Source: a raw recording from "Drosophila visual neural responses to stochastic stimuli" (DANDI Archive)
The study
The authors altered ion channel expression in single neuron types of the fly motion-detection circuit to ask how the timing of excitatory and inhibitory inputs sets the speed tuning of motion detection. Mi1 neurons are excitatory medulla inputs to the direction-selective T4 cells.

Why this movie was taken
It is one of many recordings made to measure neural responses to visual stimuli in control and manipulated flies. This is a living female control fly, with no manipulation listed (Mi1_ArcLD). The single panel shows two-photon fluorescence (930 nm excitation) in the optic lobe from ArcLight, a voltage indicator in Mi1 that dims slightly on depolarisation; voltage signals may be too small to see. The stimulus shown during this clip is not stored. The excerpt is raw frames 5321-6100 of 8498, 4 averaged per movie frame: 195 frames, 0 to 59.69 s, assuming 13 Hz (a series header says 3 Hz, taken to be an error). Frames appear already motion-corrected, which can leave black margins and jumps. 1 px smoothing, fixed contrast, gamma 0.8, enlarged 2x. Horizontal stripes or uniform flicker would probably be stray stimulus light. No scale recorded; orientation may be rotated or mirrored. The clip was not chosen for its content.

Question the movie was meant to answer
How does the membrane voltage of Mi1 neurons in an unmanipulated fly vary over time during visual stimulation?

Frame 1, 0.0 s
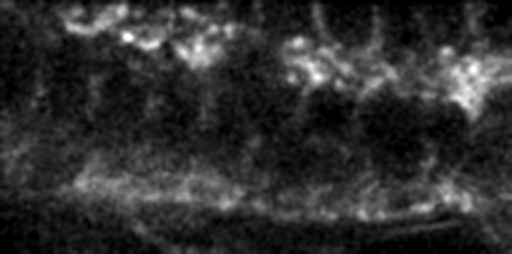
Mi1 neurons repeat once per visual column across the medulla, and each sends a thin process through the neuropil that branches at particular depths. In other work, L1 releases glutamate that falls when light rises; glutamate-gated chloride channels, with a GABA contribution, invert the sign, so Mi1 depolarises when its patch of the visual world brightens (PMC6845231). Mi1 receives this input on dendrites in M1 and M5. In M10 it makes putatively cholinergic, excitatory synapses on T4 dendrites (PMC5435463). T4 compares this excitation with differently timed inputs from neighbouring columns, so the timing of Mi1's response should influence which speeds T4 prefers. ArcLight in the membrane reports depolarisation as a small dimming.

Here the Mi1 population shows two arbor layers: clumped, bright arbors in one band and a thinner, more continuous band opposite, with columnar neurites crossing the sparse zone between. Neurites continue beyond the clumped band, no third arbor layer lies between the two, and little beyond the thin band. The clumped band is therefore probably M5, mainly input dendrites, and the thin one M9–M10, the output to T4; M1 would lie outside the field.

The brightest clump marks dense ArcLight-bearing membrane, not a more polarised cell. The voltage state cannot be read from one frame; only changes within the same arbor can reveal it.

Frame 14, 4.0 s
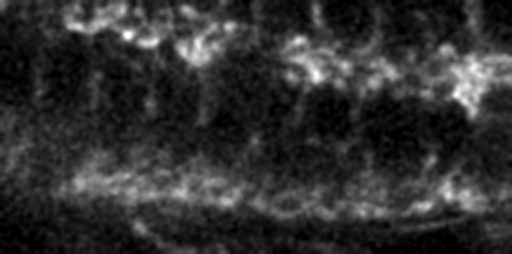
The Mi1 population shows no sustained voltage change over these 4 s. M5 arbor brightness stays within about 4% of its average. The M9–M10 arbors brighten most at the end, reaching about 7% above average at 4.0 s. That is the sign of hyperpolarisation, but a thin fibre beyond the output band, probably not Mi1, brightens by a similar amount, so the fluctuation is not specific to Mi1. The largest clump keeps its shape. The thin columnar neurites look broken or faint in single frames, yet none in the row below M5 disappears; photon noise accounts for their flicker, so it does not show neurites moving through the plane.

This does not mean Mi1 was silent. In other work, Mi1 responses to brief light changes rise and decay within a few hundred milliseconds, and each averaged frame spans about 0.3 s, so fast, graded dimming would be blunted. Neighbouring columns also view different points in space, so a patterned stimulus need not drive the whole layer together.

Thin fibres also persist beyond the presumed M9–M10 band. Since Mi1 normally ends there, they probably belong to other labelled cells or are autofluorescent tissue.

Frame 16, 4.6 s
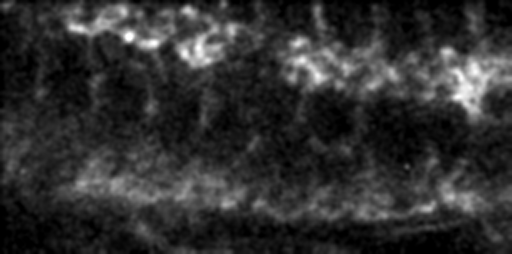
The Mi1 neurons show no voltage response that can be assigned to them. The output layer does dim: over these 0.6 s the presumed M9–M10 arbors lose about 15% along their whole width, partly because they started above average at 4.0 s. Meanwhile the M5 arbors brighten by about 4–8%.

Dimming is the direction ArcLight would report for depolarisation, and M9–M10 is where Mi1 drives T4, so a response confined to the output layer has to be considered. However, the faint tissue at the same depth beside the arbors loses about 13%, and one fibre beyond the band, probably not Mi1, about 9%. Dimming of neighbouring tissue and fibre fits a brightness fluctuation shared by everything scanned at that moment better than depolarisation. In so small a neuron, graded depolarisation should also spread to M5, which instead brightens.

The apparent loss of a ring-like profile in the output band is within photon noise, so it does not show a change in the membrane sampled. A change of a few percent in Mi1 voltage could still be hidden beneath this.

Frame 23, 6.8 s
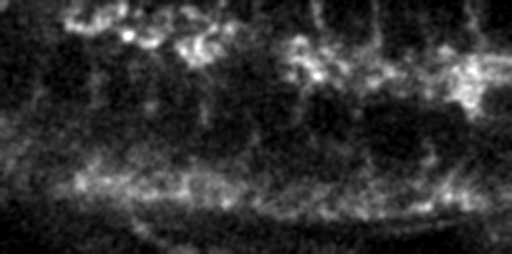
The Mi1 population shows no change that lasts over these 2.2 s. The largest M5 arbor keeps its branched outline, and its small internal changes reverse between frames. The presumed M9–M10 arbors do not continue the earlier dimming: within 0.3 s they are back to within about 3% of average. Then, at 6.8 s, they brighten by roughly 10–15% in a single frame, with the rise also seen to a smaller extent in a fibre beyond the band and in some M5 arbors.

Brightening would mean hyperpolarisation, but its arrival across unlike structures makes a shared brightness fluctuation more likely than a Mi1 event. The apparent sharpening of outer neurites and fading of inner ones is no larger than photon noise, and every columnar neurite below M5 is still present.

In other work, Mi1 responds to brief light changes with a biphasic voltage swing, depolarising and then undershooting. Averaging over 0.3 s could partly cancel those phases, so a flat record is compatible with active Mi1 cells.

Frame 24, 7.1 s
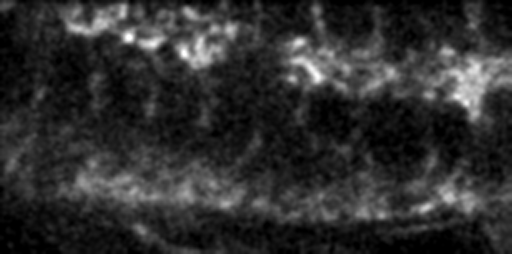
The Mi1 neurons give no voltage response that can be separated from shared fluctuation over this single 0.3 s step. The presumed M9–M10 arbors dim by about 8–15%, mostly undoing the brightening one frame earlier and ending only 2–6% below average. The M5 arbors dim too, by about 3–8%, most in the largest clump, while their outlines hold.

Dimming of both layers together is what a depolarisation spreading through the whole cell would give, so this step deserves consideration. But fibres beyond the output band, probably not Mi1, also dim by about 5–7%, and the change starts from an unusually bright frame. ArcLight signals are also small: about 2% in the mouse olfactory bulb and 5% for action potentials in cultured neurons (PMC6399427). A fluctuation common to the scanned tissue, plus photon noise, is the simpler explanation.

The columnar neurites beside M5 look longer or shorter than at 6.8 s only within noise. A small graded response feeding T4 could still lie underneath.

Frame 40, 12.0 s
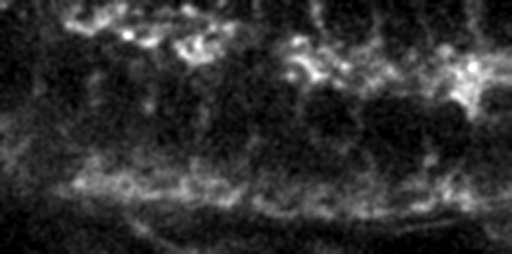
The Mi1 population shows no lasting voltage change over these 5 s. The M5 arbors keep their outlines, and their average brightness stays within about 5%. The presumed M9–M10 arbors dip by about 5–7% at 10.5 s, but for one frame only; by 10.8 s they are already within about 3% of average, and by 12.0 s slightly above it. The fibres beyond that layer dip by about 10% at 10.5 s as well, while M5 does not. Because those fibres are probably not Mi1, this brief dip is weak evidence for depolarisation of the output layer.

A thin strand along the inner edge of M5, beside the largest clump, stands out at 11.1 s. Averaging over several seconds shows unchanging membrane there, so this is probably an existing fine branch rather than growth, made conspicuous in one frame by noise. A hot spot inside that clump varies without a matching change in the surrounding membrane, so it is weak evidence for voltage.

Mi1 may still be signalling to T4. Responses this small and brief are usually recovered by averaging many stimulus-aligned trials, which this clip does not allow.

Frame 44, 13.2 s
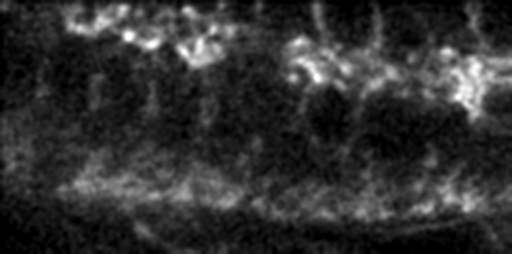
The Mi1 neurons again show no separable voltage response; instead the two arbor layers brighten one after the other, each for a single frame. At 12.9 s the presumed M9–M10 arbors are about 4–8% above average, together with the fibres beyond them. At 13.2 s M5 is about 6–7% above average, and the sparse neuropil just below it about 13%, while M9–M10 has fallen back. A hyperpolarisation of Mi1 should appear in both layers at once and not in fibres or sparse tissue, so these steps probably come from brightness shared by whatever was scanned at that moment.

The neurites between the layers change in apparent length from frame to frame. The one beside the central M5 arbors varies most, weak at 12.9 s and strong at 13.2 s, but by little more than photon noise allows, and none of the row is lost. These changes therefore do not establish tissue movement in depth or a visual response. The faintly hollow look of one neurite at 13.2 s is likewise too close to noise to read as membrane outlining a lumen.

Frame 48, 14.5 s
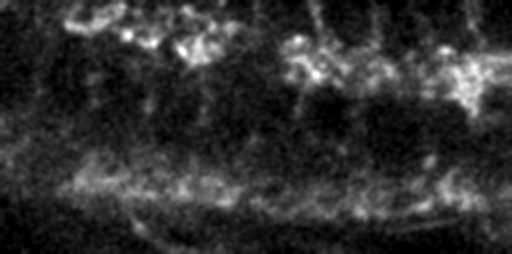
The Mi1 neurons still give no voltage signal that stands apart from noise. The largest M5 arbor settles back from its bright frame at 13.2 s and keeps its outline, while the bright strands inside it regroup from frame to frame. Its fine-scale variation is no larger than photon noise predicts for so bright a structure, so the regrouping says nothing about which branches are active or in focus.

Above the presumed M9–M10 layer, facing that arbor, a dim smear at 13.2 s looks like a compact, brighter spot by 14.5 s. Brightening would mean hyperpolarisation, but the neighbouring arbors gain only a few percent and the spot's change is within noise. It is more likely a fixed swelling on, or a bend in, a columnar neurite.

The other inner neurites remain at their columnar positions, neither lost nor clearly changed. Both arbor layers sit within about 3% of their average brightness at 14.5 s, which gives no sign of a sustained depolarisation.

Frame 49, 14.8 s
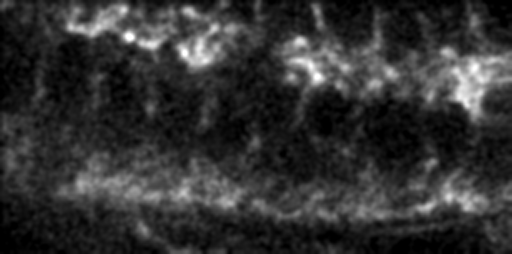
The Mi1 neurons show no separable voltage response in this 0.3 s step, although several arbors brighten. The M5 arbors farthest from the largest clump gain about 6–7%, and the M9–M10 arbors near that clump gain about as much. The largest M5 arbor itself gains only about 2%. Brightening has the sign of hyperpolarisation, and its appearance in both layers would suit a change spreading through the cell. However, the gains are uneven across columns, and a fibre beyond the output layer, probably not Mi1, brightens too, by about 7%. A fluctuation shared across the tissue is as good an explanation, and one frame cannot decide between them.

The spot facing the largest M5 arbor now looks like a dimmer, bent streak slanting toward the presumed M9–M10 arbors. Its brightness has changed by less than photon noise allows, so the apparent reshaping is not a biological event, though a streak in that direction is what a columnar neurite joining its output arbor would look like. The neurites on both sides of M5 remain in place.

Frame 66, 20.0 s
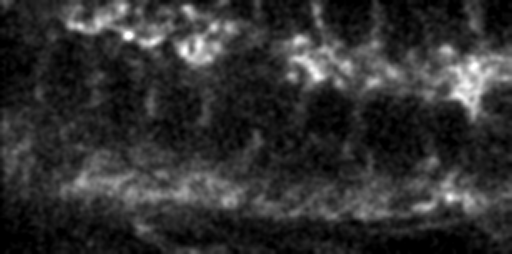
The Mi1 population shows no sustained voltage change over these 5.2 s. The M5 arbors keep their outlines, including a very bright compact one on the side away from the largest clump, and there is no sign of rapid bleaching. The presumed M9–M10 arbors fluctuate more, with one bright frame at 18.5 s about 9% above average, but no lasting dimming.

The inner columnar neurites look variable in single frames, yet they stay in place throughout. One below the M5 arbors keeps a thicker, brighter stretch at the same depth while its thinner upper part seems to come and go. Averaged over ten seconds, the thick stretch remains, so it is a fixed feature, probably a varicosity or a bend in the neurite. The thin parts hold too little ArcLight membrane to rise clearly above photon noise in each frame, which also makes them unsuitable for reading voltage.

The streak facing the largest M5 arbor likewise varies between compact spot and dim smear around a steady average, giving no support for hyperpolarisation there.

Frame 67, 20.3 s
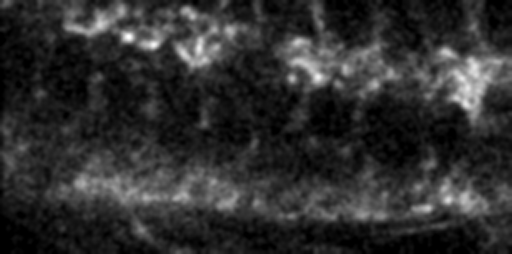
The clearest brief change so far occurs in Mi1's input layer: over this 0.3 s step all the M5 arbors dim together, by about 8–10%, not only the largest clump. That is the sign ArcLight gives for depolarisation, and a broad stimulus could act on many columns at once. Two observations weigh against it. The sparse neuropil just below M5, with little Mi1 membrane, dims more, by about 17%. The M9–M10 arbors stay level or gain about 2%, although a graded depolarisation should spread along so short a neuron. A dimming shared by everything scanned at that moment is therefore more likely, and the tissue also jumps sideways between these frames by about 3% of the spacing between columns.

That small displacement, together with photon noise, could change an M5 arbor from a ring-like to a forked profile without any remodelling. A small dark gap near the inner tip of the largest M5 arbor is present at both times. It is probably a space between ArcLight-bearing branches, perhaps filled by unlabelled partner neurites, though an unlabelled interior within a swelling is also possible.

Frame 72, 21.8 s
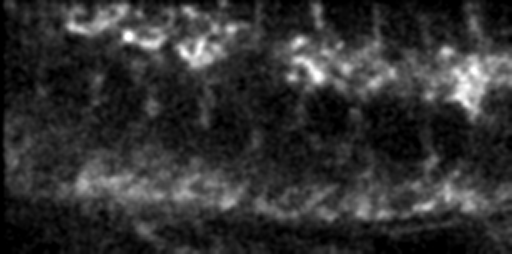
The Mi1 neurons show no sustained voltage change over these 1.5 s. The dimming of M5 at 20.3 s is already reversed in most columns by 20.6 s, and in the largest arbor by 20.9 s, so it lasted one or at most two frames. That is not too fast for a Mi1 response, but because sparse neuropil recovers with it and M9–M10 never shared it, it remains a poor candidate for depolarisation.

Near the inner side of the largest M5 arbor, a slanting process rising from the presumed M9–M10 arbors looks broad at 20.9 s and mostly broken into spots at 21.8 s. It is probably a columnar neurite leaving its output arbor at an angle, and its changing outline is within photon noise. The neighbouring compact streak persists, and at 21.8 s a faint thread runs from it toward M5, suggesting that it too is part of a columnar neurite.

The brain also moved sideways, since the motion-corrected edge shifts at 21.5–21.8 s. The arbors keep their shapes through this, so the displacement was small.

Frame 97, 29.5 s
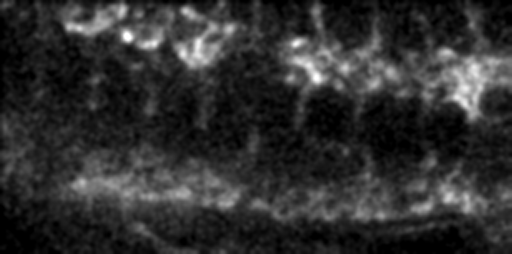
The Mi1 population shows no sustained voltage change over these 7.7 s, though its input layer has another abrupt step. The largest M5 arbor is about 7% above average at 23.1 s and 7% below it at 23.4 s, and is back near average by 24.3 s. The other M5 arbors drop at the same moment by about 5–9%, as does the sparse neuropil below, while M9–M10 does not dim. As dimming reports depolarisation, this is a candidate, but loss of signal in neuropil and none in the output layer again favour a shared fluctuation.

Averaging the first 30 s brings out what single frames hide: the streak facing the largest M5 arbor belongs to a neurite that leaves M5, thickens just above the output layer and enters M9–M10. It directly shows one column's Mi1 linking the two layers. The neurites below the central M5 arbors, clear at 24.3 and 29.5 s, are likewise present throughout, one visibly joining its arbor.

A thin strand curves beside the largest M5 arbor around a dark pocket. It is steady in the average, so it is an existing branch, and the pocket is probably filled by unlabelled neurites.

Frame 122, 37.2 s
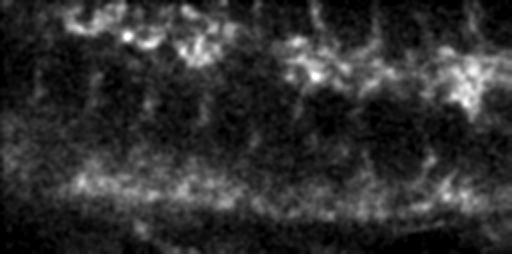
The Mi1 population again shows no sustained voltage change over these 7.7 s. At 30.5 s the M9–M10 arbors brighten by about 6–10% above average and M5 by about 5%, but a fibre beyond the output layer, probably not Mi1, gains about 10% too, and all are back near average one frame later. At 32.6 s the largest M5 arbor alone is about 9% brighter, again for one frame. Single-frame brightening has the sign of hyperpolarisation, but without a repeat it cannot be told from fluctuation.

The column-by-column layout is steady. On the side away from the largest M5 arbor, the outermost inner neurite is present in every frame, although it looks faint at 34.8 s. With its neighbours it forms an evenly spaced row, as expected if each Mi1 sends one neurite through its own column.

Facing the largest M5 arbor, the bent streak appears long at 32.0 s, short by 34.8–36.0 s and tailed again at 37.2 s, changes within photon noise. It is the thick stretch of a columnar neurite, and the slanting process beside it is probably another joining its output arbor.

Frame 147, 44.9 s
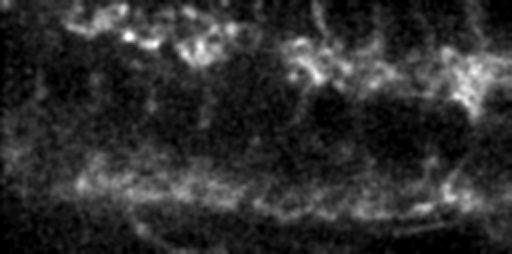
The Mi1 population shows no sustained voltage change over these 7.7 s that can be separated from the surrounding tissue. Both layers average about 1–2% below their mean, and a fibre beyond M9–M10, probably not Mi1, is about as much dimmer, so the decline is not specific to Mi1. The output layer has three brief dips, of about 8% on average, at 38.8, 42.2 and 43.4 s. They might suggest depolarisation of the arbors contacting T4, but the fibres beyond dip equally or more each time, and brighten by about 14% at 43.7 s, faster than the arbors. A fluctuation shared by the scanned tissue explains them better.

At 44.9 s a slanting process rises from the presumed M9–M10 arbors toward the tapered inner tip of the largest M5 arbor. It is probably that column's neurite, carrying graded signals to the T4 contact layer, although the stretch between them is too dim to prove continuity. On the outer side, a neurite runs almost unbroken into the central M5 arbors.

Hot strands in the largest arbor regroup no more than photon noise predicts, so they do not reveal activity.

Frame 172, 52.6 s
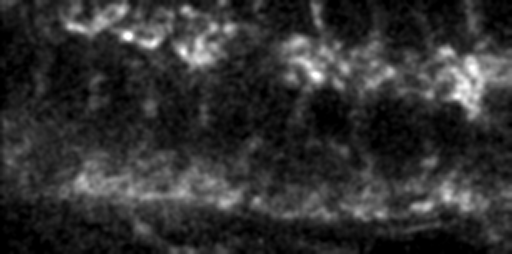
The Mi1 population shows no sustained voltage change over these 7.7 s; both arbor layers average within about 1.5% of their usual brightness. M5 peaks at 48.9 s, about 3–8% above average, and the presumed M9–M10 arbors peak at 52.3 s, about 4–9% above. Each peak lasts one frame. At 48.9 s the fibres beyond the output layer are dimmer, so this brightening is at least not common to the whole field, but M9–M10 rises only slightly. At 52.3 s the fibres brighten with the output arbors. Neither peak can be assigned to hyperpolarisation.

The columnar wiring is unchanged. Several inner neurites are easy to see together at 47.4 s in an evenly spaced row. On the outer side, a second neurite enters M5 beside the brighter one; it looks weak at 52.6 s but is still present. These are probably neighbouring columns' Mi1 neurites continuing outward toward M1.

Facing the largest M5 arbor, two slanting processes rise from the presumed M9–M10 arbors at 48.6 and 51.4 s. One is the thick stretch of a neurite that reaches M5. The other fades before the arbor's tip, so that link remains a guess.

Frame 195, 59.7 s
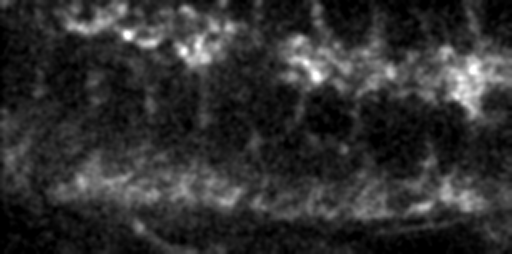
The Mi1 population ends the clip without a sustained voltage change. M5 dims for single frames at 52.9, 53.5 and 56.0 s, by about 4–9% below average in most columns. This is the sign of depolarisation in the layer where Mi1 receives L1 input, and M9–M10 does not share it. At 53.5 and 56.0 s, though, the sparse neuropil just below M5, which holds little Mi1 membrane, dims as much or more. Shared fluctuation remains likelier. The largest M5 arbor's hot spot at 58.5 s disappears within 1.2 s without a matching change across the arbor, as photon noise would produce.

The column-by-column wiring stays legible. Facing the largest M5 arbor, the compact streak is a fixed thickening on a neurite that runs from M5 into M9–M10, probably a varicosity or bend. The neighbouring slanting process leans toward the arbor's tip, so the two probably serve adjacent columns. A neurite below a central M5 arbor joins it.

Mi1's fast, graded signals to T4 would need stimulus-aligned averaging to reveal; this clip cannot show that they were absent.

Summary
Mi1 neurons repeat once per visual column and carry brightness-increase signals to T4. In other work, falling L1 glutamate, with a GABA contribution, lets Mi1 depolarise when its patch of the scene brightens (PMC6845231), and Mi1's putatively cholinergic synapses excite T4 dendrites in M10 (PMC5435463). Response timing should help set T4's speed preference.

Here Mi1 membrane forms clumped arbors, probably M5 input dendrites, and a more continuous band, probably the M9–M10 output, joined by an evenly spaced row of columnar neurites. One neurite can be followed from M5 into M9–M10 in averaged frames. Over 59.7 s the arbors and neurites stay in place: ten-second averages of each zone are almost identical, and bleaching is at most about 4%. Neurites and strands that seem to appear, fade or regroup in single frames do so within photon noise. Whole layers also brighten or dim by up to about 9% for one or two frames, often together with neighbouring neuropil or fibres that are probably not Mi1 (4.6, 20.3, 43.4 s). Sideways movement is small, about 3% of the column spacing at 20.3 s.

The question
This movie does not answer how Mi1 voltage varies during visual stimulation, but it sets a limit. The average brightness of each layer over any 3 s stays within about 3% of its clip mean, so no large, sustained, population-wide ArcLight change occurred. A regular 0.5 Hz modulation of 3% peak to peak, added to both layers as a test, would have been detected. The main brief dimmings (M9–M10 at 4.6 s; M5 at 20.3 and 23.4 s) were in only one layer and were shared by nearby non-arbor tissue, so they cannot be assigned to depolarisation. Expected signals are a few percent or less and probably last a few hundred milliseconds, whereas each frame averages about 0.3 s and the stimulus is unknown. Mi1 may have responded throughout, especially if columns responded at different times. Unaveraged traces from individual arbors, aligned to the stimulus and corrected for fluctuations shared by the scanned tissue, would be needed.

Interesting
1. The presumed M9–M10 layer brightens and dims by about 3% peak to peak every 2.9 s (0.35 Hz) across the clip, with nearly constant phase, and most M5 arbors do not. This is unlikely by chance (about 1 in 300 after searching all frequencies). It could be a stimulus-driven output signal, but some fibres and neuropil scanned at the same moment show a similar fractional rhythm, so stray light or a scanning fluctuation is at least as likely. Low confidence; the stimulus record and unaveraged frames would decide.

2. M5 arbors are interrupted between the central group and the group farther from the largest arbor, while the output band continues beneath (0.0–59.7 s). At the expected column position a neurite is visible on both the outer and the inner side of this gap. That column is therefore probably labelled, with its main M5 arbor out of the plane or unusually small. Moderate confidence; a depth stack would decide.

3. Several inner neurites have thicker, brighter stretches that persist in every ten-second average. These are fixed features, probably varicosities, perhaps synaptic, or bends crossing the plane. High-resolution stacks with a presynaptic marker, or the connectome, would test this.

4. Thin fibres run along the far side of the presumed M9–M10 layer. They could be other labelled neurons, glial processes or autofluorescent trachea. Their presence is near certain, a non-Mi1 identity only probable. Flies without ArcLight, and glial or tracheal markers, would separate these.

